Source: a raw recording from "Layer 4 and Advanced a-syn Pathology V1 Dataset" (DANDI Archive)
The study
Alpha-synuclein preformed fibrils (PFFs), which seed Lewy-like aggregates, were injected into mouse primary visual cortex (V1). Neuronal calcium was imaged there in vivo, in layer 4 at 3-6 months after injection and, in another mouse line, at 11-13 months, to follow activity as pathology advances.

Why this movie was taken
It is one of many runs in the collection, not chosen for its content, and may be uneventful. It is a spontaneous activity run in a live Scnn1a-Cre:GCaMP8s mouse, 5 months after injection; whether the mouse received fibrils or was a control is not stated. GCaMP8s, mainly in layer 4 excitatory neurons, brightens when they fire; it does not label aggregates. Left: two-photon fluorescence, fixed contrast. Right: same field, dF/F above each pixel's 30th percentile in this clip, 0% (black) to +116% (white); fine speckle is noise and embossed edges are tissue motion. Imaged at 10 Hz, four raw frames averaged per movie frame (0.4 s), so faster events are blurred; 150 frames, 0-59.6 s, from raw frames 173-772 of 3000. Rigidly aligned, smoothed, downsized; bleaching not corrected. Scale not recorded; orientation may be rotated or mirrored.

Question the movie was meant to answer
What spontaneous activity, if any, do the labelled V1 neurons show over this minute, and how is it distributed across cells and time?

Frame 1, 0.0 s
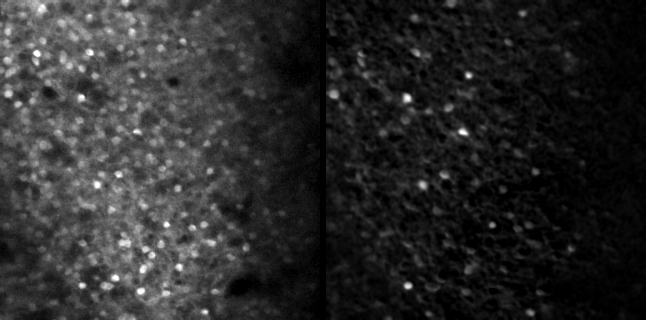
The labelled cells are mainly layer 4 excitatory neurons of V1, which normally receive visual input from the thalamus, amplify it through local recurrent connections and pass it on, largely to layer 2/3. When one fires, calcium enters through voltage-gated channels and GCaMP8s brightens, then dims over some hundreds of milliseconds as calcium is cleared. Many small, closely packed cell bodies sit in a diffuse glow of labelled dendrites and axons, and the larger dark gaps are probably blood vessels. Labelled tissue fades toward one side, which could reflect weaker expression, a tilted plane or poorer optical access.

The run asks how these neurons fire without a designed stimulus, when thalamic drive, recurrent input and behavioural state set the activity. In fibril-injected mice, synuclein aggregates could alter that balance, but this animal's treatment is unknown and aggregates are not visible here.

At this moment firing is sparse: roughly a dozen scattered somata stand clearly above their own baseline, a few strongly, while most of their neighbours are quiet. Several cells that are bright in raw fluorescence show little dF/F, so their brightness more likely reflects indicator level or resting calcium than current spiking. The surrounding neuropil is also low, which argues against a population-wide burst now.

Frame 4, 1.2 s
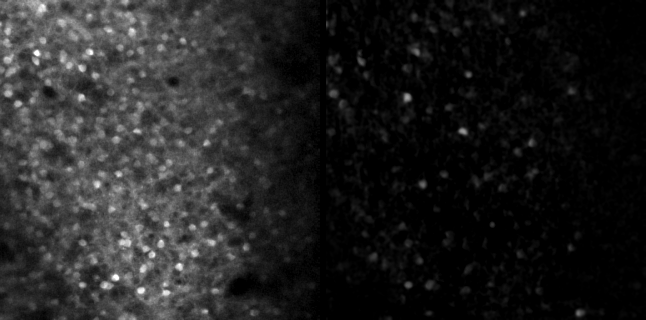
The active layer 4 neurons are mostly quieting, as calcium entry falls behind clearance and GCaMP8s dims. Many of the somata that stood out at the start fade together over the 1.2 s, some almost to baseline, while the two strongest dim but stay clearly raised. Isolated spikes would usually clear faster with this indicator, so those cells probably fired bursts or are still spiking at a lower rate.

The decline is not uniform. One neuron peaks at about 0.4 s, after its neighbours have begun to fade, and another near the field's edge brightens only at 1.2 s, so cells are still being recruited individually.

The diffuse neuropil signal also falls, although tissue motion exaggerated its texture in the first frame. This qualifies my earlier reading: the clip may have opened on the tail of a weak, shared active period, with dendritic and axonal activity subsiding alongside the somata. Shared input, such as thalamic or state-related drive, could explain that, but neither was measured.

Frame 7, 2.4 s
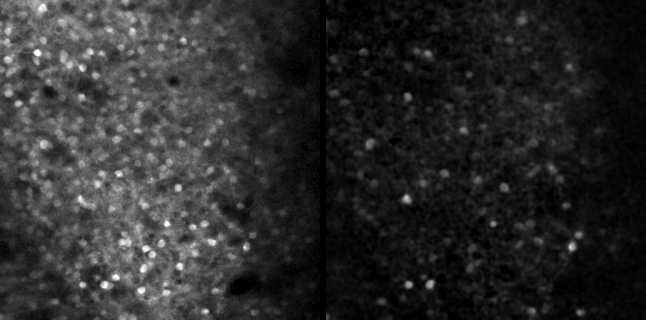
The layer 4 population is turning over: a new set of neurons begins firing while earlier ones wind down, and the shared background activity recovers. One neuron left of centre, near baseline until 1.6 s, brightens by 2.0 s and is among the strongest by 2.4 s. A neighbouring pair near the dim side of the labelled tissue follows the same course, so spiking probably continued across more than one 0.4 s frame. Another soma rises and then holds a plateau, which suggests repeated firing, whereas the neuron that was strong near the centre at 1.2 s keeps dimming.

The diffuse neuropil signal rises from 1.6 s across much of the field, probably reflecting more activity in labelled dendrites and axons, though a small focus shift could contribute. With only scattered somata joining, this looks like weak shared drive reaching threshold in a few cells, rather than a synchronous burst. The pair's closeness could mean common input, but one episode cannot show it.

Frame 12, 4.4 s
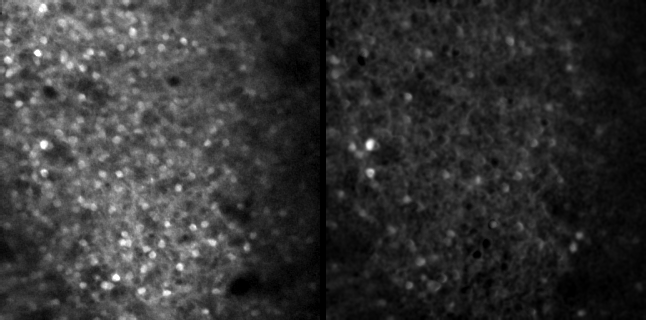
Firing shifts to a small local group of layer 4 neurons while the earlier active cells wind down. The neuron that had held a plateau stays moderately raised until 3.2 s, then brightens steeply to more than double its baseline by 4.0 s and is still strong at 4.4 s, as if sustained spiking had escalated into a burst. Small somata beside it rise more weakly from about 3.6 s, and another close neighbour brightens only at 4.4 s. This staggered order could reflect shared input or local recurrent excitation, though glow from the brightest cell may add to its nearest neighbours.

The dim-side pair active at 2.4 s, and another close pair low in the field, lose only a third to half of their signal by 3.2 s, before the tissue visibly shifts, and then stay moderately raised. Spiking has therefore probably slowed in them rather than stopped.

The diffuse signal rises at 4.0-4.4 s, but several bright somata simultaneously drop below baseline, which suggests a focus shift and makes a true neuropil increase uncertain. The same shift could exaggerate the last neighbour's onset. The mouse may have moved, but its behaviour is not shown.

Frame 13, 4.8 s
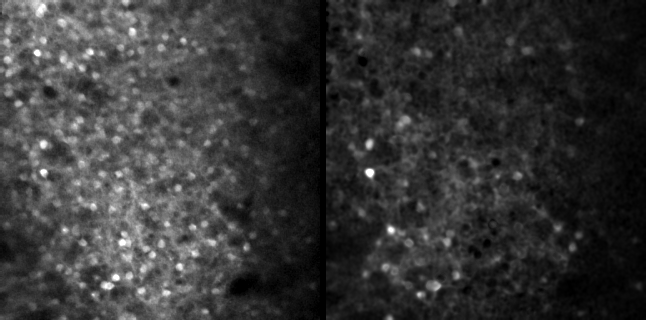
The local group of layer 4 neurons may be handing its firing on: the late-joining neighbour climbs to the strongest signal in the field, while the neuron that led at 4.0-4.4 s dims. The neighbour's continued rise fits a burst still adding calcium faster than the cell can clear it. However, the leader's profile also narrows, so part of its decline may mean that the plane now cuts it off-centre.

A scatter of somata brightens together toward the lower part of the labelled tissue, one of them strongly. This looks like broader recruitment, but I would not count it as a shared burst. Some of these cells were barely visible in raw fluorescence at 4.4 s, others have vanished, and dark, below-baseline somata persist nearby. A focus shift bringing different cells into the plane explains that mixture best, probably with some real firing among them. The patchy neuropil increase is equally uncertain.

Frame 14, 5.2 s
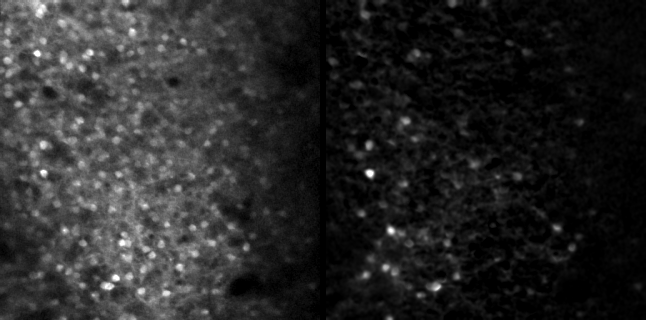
The layer 4 network falls back to sparse firing in a few neurons as its diffuse signal drops across nearly the whole field within 0.4 s. The late-joining neighbour remains the strongest cell, still at about double its baseline, so it has probably kept spiking, although some of its brightness may be calcium still being cleared. The earlier leader dims by more than a third, in line with a burst that is ending.

Several somata in the lower labelled tissue, including one strong cell, stay bright while the surrounding neuropil darkens. This does not by itself show that they are firing, because the plane stays where it moved at 4.4-4.8 s and any soma it newly cuts would stay bright too. Others around them fade, and one large soma shrinks to a smaller, off-centre bright patch, so smaller movements probably continue.

The neuropil fall could mean that shared synaptic drive is ending. However, raw fluorescence drops by about 11% almost equally in dim and bright tissue, abruptly and with streaked texture. A brief movement or a change in the light collected could do the same, so these cannot be separated here.

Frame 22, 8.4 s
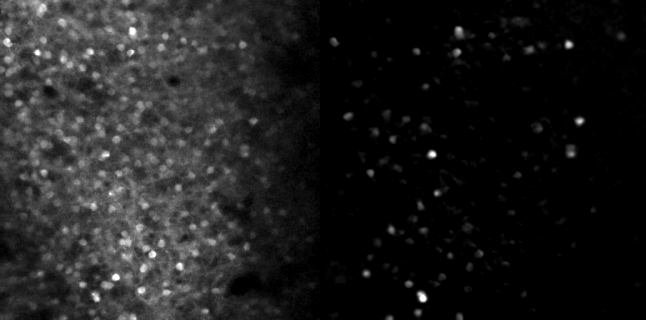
A new, widely scattered set of layer 4 neurons appears active, then the activity around them subsides, but a further step of the imaging plane at 6.4 s accounts for part of the changeover. The long-active late joiner stays strong through 6.8 s and dims by 7.2 s, so it probably fired repeatedly for over two seconds. A central neuron, faint at 5.6 s, peaks at 6.8 s, halves by 7.6 s and is strong again at 8.0-8.4 s while the plane is nearly steady, which points to separate bursts. A neuron near the lower border keeps climbing to 7.2 s and holds, and an upper one flares only briefly at 7.2 s; both changes follow the step, so they are probably real firing.

Two neurons on the dim side switch on within one 0.4 s frame exactly at the step and then hold. Continued spiking would give such plateaus, but so would somata that have just come into the plane.

The neuropil signal recovers by 6.4 s, then falls in steps almost everywhere by 8.0-8.4 s. This decline takes longer than the drop at 5.2 s and ends without streaked texture, so waning dendritic and axonal activity is plausible, though movement at 6.4-7.2 s clouds its start. Shared drive may have helped start the firing, but it was not measured.

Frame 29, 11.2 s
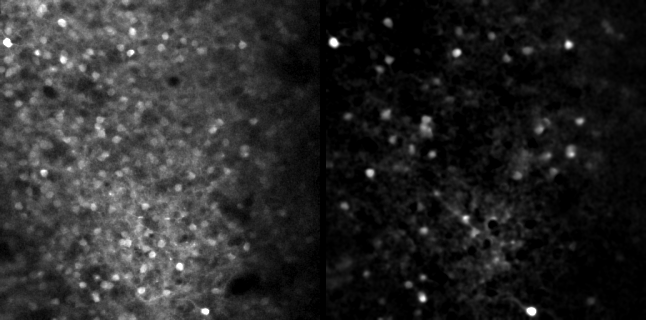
Layer 4 firing is renewed after a brief lull, while the imaging plane drifts further into different tissue. Activity is lowest at 8.8 s, then several lower somata and the neuropil around them rise at 9.2 s, and the diffuse signal spreads by 9.6 s. A neuron at the field's edge, faint at 8.8 s, is strong by 9.6 s and stays so through 11.2 s, which points to sustained spiking. The long-active central neuron dims gradually, as expected when a burst ends and calcium is cleared.

By 10.4 s another soma near the lower border is very bright, with a thin attached neurite also visible. Calcium may have risen in both during a burst, although the neurite could also have just entered the plane. Several lower somata become persistent below-baseline holes while small bright spots and a thin process appear between them, and the cell pattern changes steadily in every part of the field from 8.8 to 11.2 s. Many of the new bright somata, and the patch of lower neuropil, are therefore probably different tissue coming into focus. The steep rises of the edge and lower-border neurons outpace that drift and are safer evidence of firing. Renewed shared drive remains possible but is not shown.

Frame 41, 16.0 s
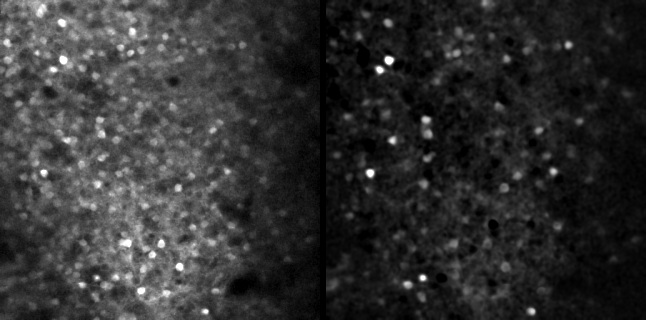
Sustained firing passes to a closely spaced pair of layer 4 neurons while earlier active cells run down. Both are only moderately raised at 12.0 s. One leads at 12.8 s, its neighbour jumps 0.4 s later, and both stay at or near the top of the display range through 16.0 s. GCaMP8s would dim well within that time after isolated spikes, so both probably keep firing. The stagger could reflect shared input with different thresholds or a connection between them, but one episode cannot tell.

The edge neuron fades from about 13.6 s and the lower-border neuron after 14.4 s, along with its neurite, as expected when bursts end. Another neuron on the left holds strong throughout, so persistence varies between cells.

The diffuse signal rises around 13.6 s, dips at 14.4 s and recovers by 16.0 s without matching the pair's plateau. Cell-specific excitability or selective input therefore seems likelier than population-wide drive to sustain them. Below-baseline somata near the pair and elsewhere are cells left out of focus, but the plane is nearly steady through this interval, so the pair's onset and the two declines are probably real. The unusually large number of raised somata is less secure, because their baselines come mostly from times when the plane cut other tissue.

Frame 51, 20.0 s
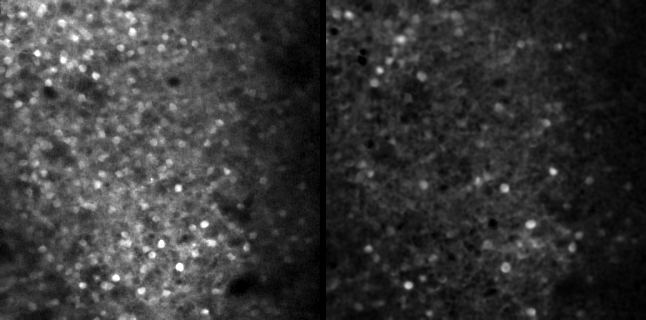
The imaging plane moves back between about 17 and 18 s, so much of this turnover between layer 4 neurons is a change in which cells are sampled, with real firing mixed in. The long-active neuron on the left falls by about a third from 17.2 to 18.0 s, just as the plane returns, and a central column of somata fades mostly by 18.0 s; focus loss probably contributes to both. The closely spaced pair behaves differently. It stays strong to 18.8 s, after most of the return, and falls steeply only from 19.2 s, which fits bursts thinning out while calcium is cleared.

A soma near the pair, another in the upper left and the neuropil around them brighten at 17.6-18.0 s, hold to 19.2 s and then begin to subside. Lower in the field, another neuron rises from 18.0 s and stays strong, with patchy neuropil rising around it by 19.2-20.0 s. These could be brief local episodes of recurrent or shared input.

However, that lower neuron was below baseline at 16.0 s, and another dark soma there has returned to high raw fluorescence with little dF/F, as expected if both came back into the plane. A right-of-centre neuron that is raised throughout and strengthens at 19.2 s is safer evidence of firing.

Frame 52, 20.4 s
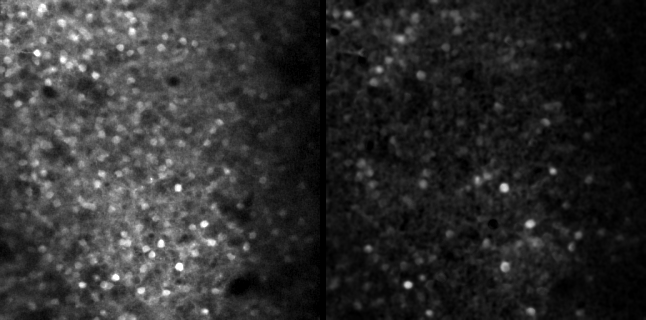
The layer 4 population drops back toward sparse firing: the diffuse dendritic and axonal signal falls across almost the whole field within 0.4 s, while a handful of neurons stay active. One soma just right of centre brightens against this falling background and is now among the strongest, so it has probably fired again. Two small neighbours beside it also hold or rise slightly. Several other somata keep most of their signal, whereas one nearer the dim side of the tissue fades, as it would if its spiking had slowed. Lower in the field, a faint patch of neuropil outlasts the general decline.

Waning shared synaptic drive could produce the fall, with the persistent cells sustained by their own inputs or excitability. However, a thin process appears near the upper left edge where below-baseline holes had been, and a new dark spot opens elsewhere. The plane is still settling back toward its usual depth by a small amount, so focus probably accounts for part of this abrupt drop.

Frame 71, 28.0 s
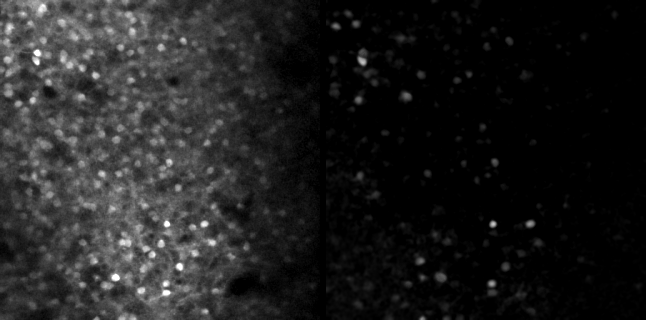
The layer 4 network falls into another shared lull, shallower than the one at 8.8 s, while individual neurons keep taking turns firing. The neuron just right of centre stays strong to 21.6 s and fades by 22.8-24.0 s, as calcium is cleared after a burst. A neuron below it stays strong through 26.8 s and is down to about half its peak at 28.0 s, which needs repeated spiking. Other onsets are staggered: an upper-left soma from 22.8 s, two touching somata near the left edge from 24.0 s, and a lower neuron that peaks at 25.6 s, then declines. Another lower neuron, in focus but only weakly raised until 26.0 s, climbs at 26.4-27.6 s and stays bright as the lull sets in.

A broad neuropil patch toward the upper dim side brightens at 21.6-22.8 s with few strong somata, probably reflecting local synaptic drive that recruits few cells. By 28.0 s the diffuse signal is near or below baseline almost everywhere, yet several somata remain bright and few dark holes or streaks appear. The plane has been steady since about 24 s, so a real lull in dendritic and axonal activity is more plausible than at 20.4 s, though a small brightness change could add to it.

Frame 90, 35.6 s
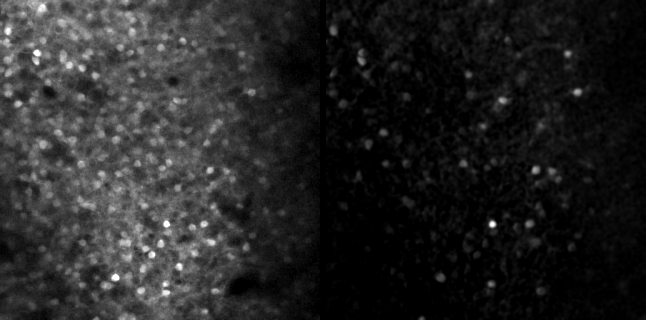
Layer 4 firing moves out of the lull toward the dim side of the labelled tissue, while one lower neuron stays active throughout. That cell is already raised at 28.0 s, strengthens by 33.2 s and is still the strongest at 35.6 s, so it must keep spiking to replace the calcium it clears. A neuron above and to its right switches on by 29.2 s, peaks around 30.4-32.0 s, dims by 34.4 s and brightens again at 35.6 s with small neighbours, which suggests separate bursts. The touching pair near the left edge runs down from about 31 s.

The diffuse signal returns weakly at 30.4 s and ebbs by 32.0 s, with little effect on these cells. A left-side soma flares around 34.4 s, and another in the upper tissue rises from then on. By 35.6 s two dim-side neurons and the neuropil around them join, consistent with local shared drive. The imaging plane is nearly steady over these seconds, which makes these onsets more trustworthy than those before 20 s. A thin process appears beside one of the dim-side cells and the lower-left neuropil darkens, so a slight tilt may still exaggerate the regional contrast.

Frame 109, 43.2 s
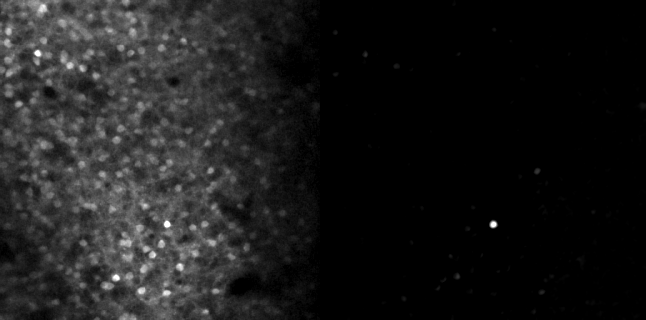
One layer 4 neuron keeps firing as the shared activity around it dies away. The lower cell active since about 26.4 s holds a nearly unchanged, very strong signal through 43.2 s, so it probably keeps spiking to maintain high calcium. Unusually slow calcium clearance could contribute, and with treatment unknown this persistence cannot be tied to synuclein.

The two dim-side neurons run down gradually after 38.0 s. The neuron above and to the right of the persistent cell falls near baseline by 39.2 s, rises again at 40.8 s and then fades, supporting separate bursts. A lower-border neuron flares at 40.8 s and is weak by 42.0 s.

The diffuse signal weakens at 38.0 s, partly returns by 40.8 s, then disappears almost everywhere by 43.2 s. Synaptic drive may be waning, but streaked tissue motion at 42.0 s precedes this loss. Raw fluorescence then dims by about 17% within 0.8 s, by similar fractions in dim and bright tissue, while somata stay recognisable. Movement-related focus change or altered blood absorption could therefore exaggerate the lull.

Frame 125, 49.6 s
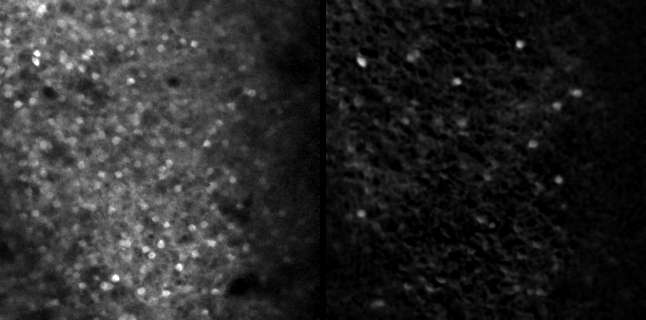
The long-firing lower neuron finally stops as other neurons brighten in the upper tissue and along its dim side. It stays very strong through 46.4 s, is down to about half by 47.6 s and is nearly at baseline by 49.2-49.6 s, with its soma still visible about as brightly as in the seconds before its long episode. A halt in spiking followed by calcium clearance explains this better than loss of focus, although the plane shifts at 46.0 s and again from 47.6 s and may have steepened the decline. The fall over two to three seconds also weakens my suggestion that unusually slow clearance sustained the plateau.

A close pair on the left and a neuron above it are raised at 46.4 s; the pair fades by 47.6 s, while the third cell runs down more slowly. Another upper-left soma then strengthens by 48.4 s. The upper central neuron and at least four on the dim side rise almost together at 47.6-48.4 s. Shared input could recruit them at once, but their onset coincides with the second plane shift, so some may simply have come into focus.

The diffuse signal flickers on at 46.0 s, vanishes by 47.6 s and returns broadly. Shared drive may be recovering, but embossed edges at 46.0-46.4 and 48.4-49.6 s show that movement contributes.

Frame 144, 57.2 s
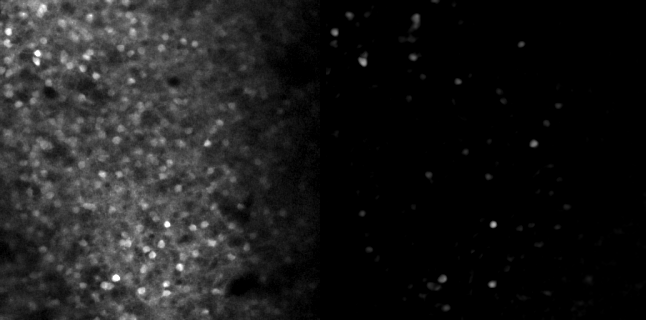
Layer 4 firing stays distributed among individual neurons, with brief local recruitment and no sustained population burst. The upper central neuron and one on the dim side remain raised throughout, peak around 53-55 s and dim by 57.2 s, as expected if repeated spiking intensified and then slowed. Other dim-side neurons take turns: one peaks at 52.0 s, another at 54.8 s. Near the lower border, a cluster of somata and the neuropil around it brighten at 54.8 s, consistent with shared local input, and some of the cluster outlasts the neuropil.

The lower neuron that fell silent by 49.6 s stays at baseline until 55.6 s, then switches back on at 56.0 s and is strong by 56.8-57.2 s. The plane barely changes as it does, so it is probably spiking again, and its earlier stop was probably a real pause.

The diffuse signal is nearly lost at 53.6 s, returns with embossed edges by 56.0 s, and vanishes at 57.2 s as raw fluorescence dims broadly. Somata staying bright argues against a complete loss of focus, but movement or altered blood absorption could exaggerate this lull in synaptic drive. The upper-left soma raised at 49.6 s shrinks to a dark-edged crescent at 50.8-52.0 s, then recovers, so movement probably shaped part of its time course.

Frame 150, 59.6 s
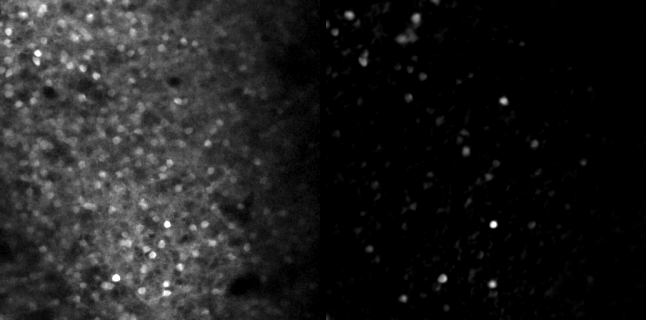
A brief wave of diffuse activity crosses the layer 4 network and recruits only a few neurons. The neuropil brightens first around the lower border and dim side at 57.6 s, spreads into the upper tissue by 58.4 s, lingers there at 58.8 s and is nearly gone by 59.6 s. This order could reflect synaptic drive shifting across V1, but embossed edges mean that tilt or focus movement could mimic part of it.

A lower-border neuron peaks as the wave passes at 58.0-58.4 s, then dims. An upper cluster peaks near 58.8 s and partly fades. One dim-side neuron climbs from near baseline to strong by 58.8 s and outlasts the local neuropil, as does the bright lower neuron, so both probably keep spiking through their own inputs or excitability.

The minute ends as it ran: sparse, rotating firing, with some multi-second bursts, weak shared fluctuations and no clear population-wide burst.

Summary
Layer 4 excitatory neurons combine thalamic and recurrent input, and a cell spikes when that drive reaches its threshold. Calcium entry then brightens GCaMP8s until clearance dims it. Here, firing was sparse and rotated among scattered neurons for the whole minute. It opened with about a dozen active somata that soon faded, and a local group fired at 3.6-5.2 s. From about 4.4 to 18 s the plane was displaced, and many apparent recruitments and plateaus follow it. Within that stretch, a close pair still fired convincingly, from about 13.2 to 18.8 s. One lower neuron switched on at about 26.4 s, kept firing through lulls at 28 and 43 s, stopped after 46.4 s and resumed at 56.0 s. Upper and dim-side neurons brightened around 48 s, partly with another plane shift, and a brief diffuse wave at 57.6-58.8 s recruited few cells.

The diffuse dendritic and axonal signal repeatedly rose and fell, which may reflect weak shared drive, while individual inputs or excitability probably sustained the longer bursts. No clear population-wide burst occurred.

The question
The movie answers this partly. It shows spontaneous activity clearly: few neurons are strongly active at once, they are scattered across the labelled tissue, and they turn over within seconds. Usually six or fewer somata stand more than 50% above their surroundings, and only one or two do from 32 to 47 s. Counts reach 15 near 13 s, but the plane was displaced then, so this peak is probably inflated. Recruitment is sometimes local, as at 4.0 and 54.8 s. Evidence is best from 24 to 45 s, when the plane was nearly steady.

The fraction of active cells, spike rates and true synchrony remain unresolved, and averaging hides fast events. Behaviour and treatment are unknown. Axial shifts of several microns can occur in awake mice and distort activity signals (PMC7318612), but this mouse's movement was not recorded. In other work, fibril seeding raised spontaneous activity and synchrony in layer 2/3 somatosensory neurons (PMC8643497), but nothing here can be attributed to synuclein.

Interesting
1. One lower neuron stays above half its peak for about 18 s, falls to baseline for several seconds, then fires again. The longest comparable episodes in three other one-minute runs from this dataset last 8-12 s. It could have persistent drive, unusual excitability or altered calcium handling; its fall within a few seconds makes very slow clearance less likely. I am fairly confident in the long episode because the plane was steady and neighbours changed independently, but not in its cause. Targeted electrical recording during imaging, compared between fibril and control mice, would test it.

2. The left-side neuron that leads at 4.8 s fades by 8.8 s and is strong again from 11 to 17 s, so it probably fired in two episodes. However, both lie within the plane's displacement, and the second ends as the plane returns. Confidence is moderate for two episodes and low for their timing; volumetric imaging or a static red marker would settle it.

3. Neuropil can rise or fall while few somata follow, as at 21.6-22.8 and 58.0-59.6 s. Several of its fastest falls, at 5.2 and 42.8 s for example, dim the tissue by nearly equal fractions. This may reflect subthreshold shared drive, changing arousal, blood absorption or movement. Confidence is low; thalamic axon imaging with pupil, running and calcium-independent fluorescence records would test it.

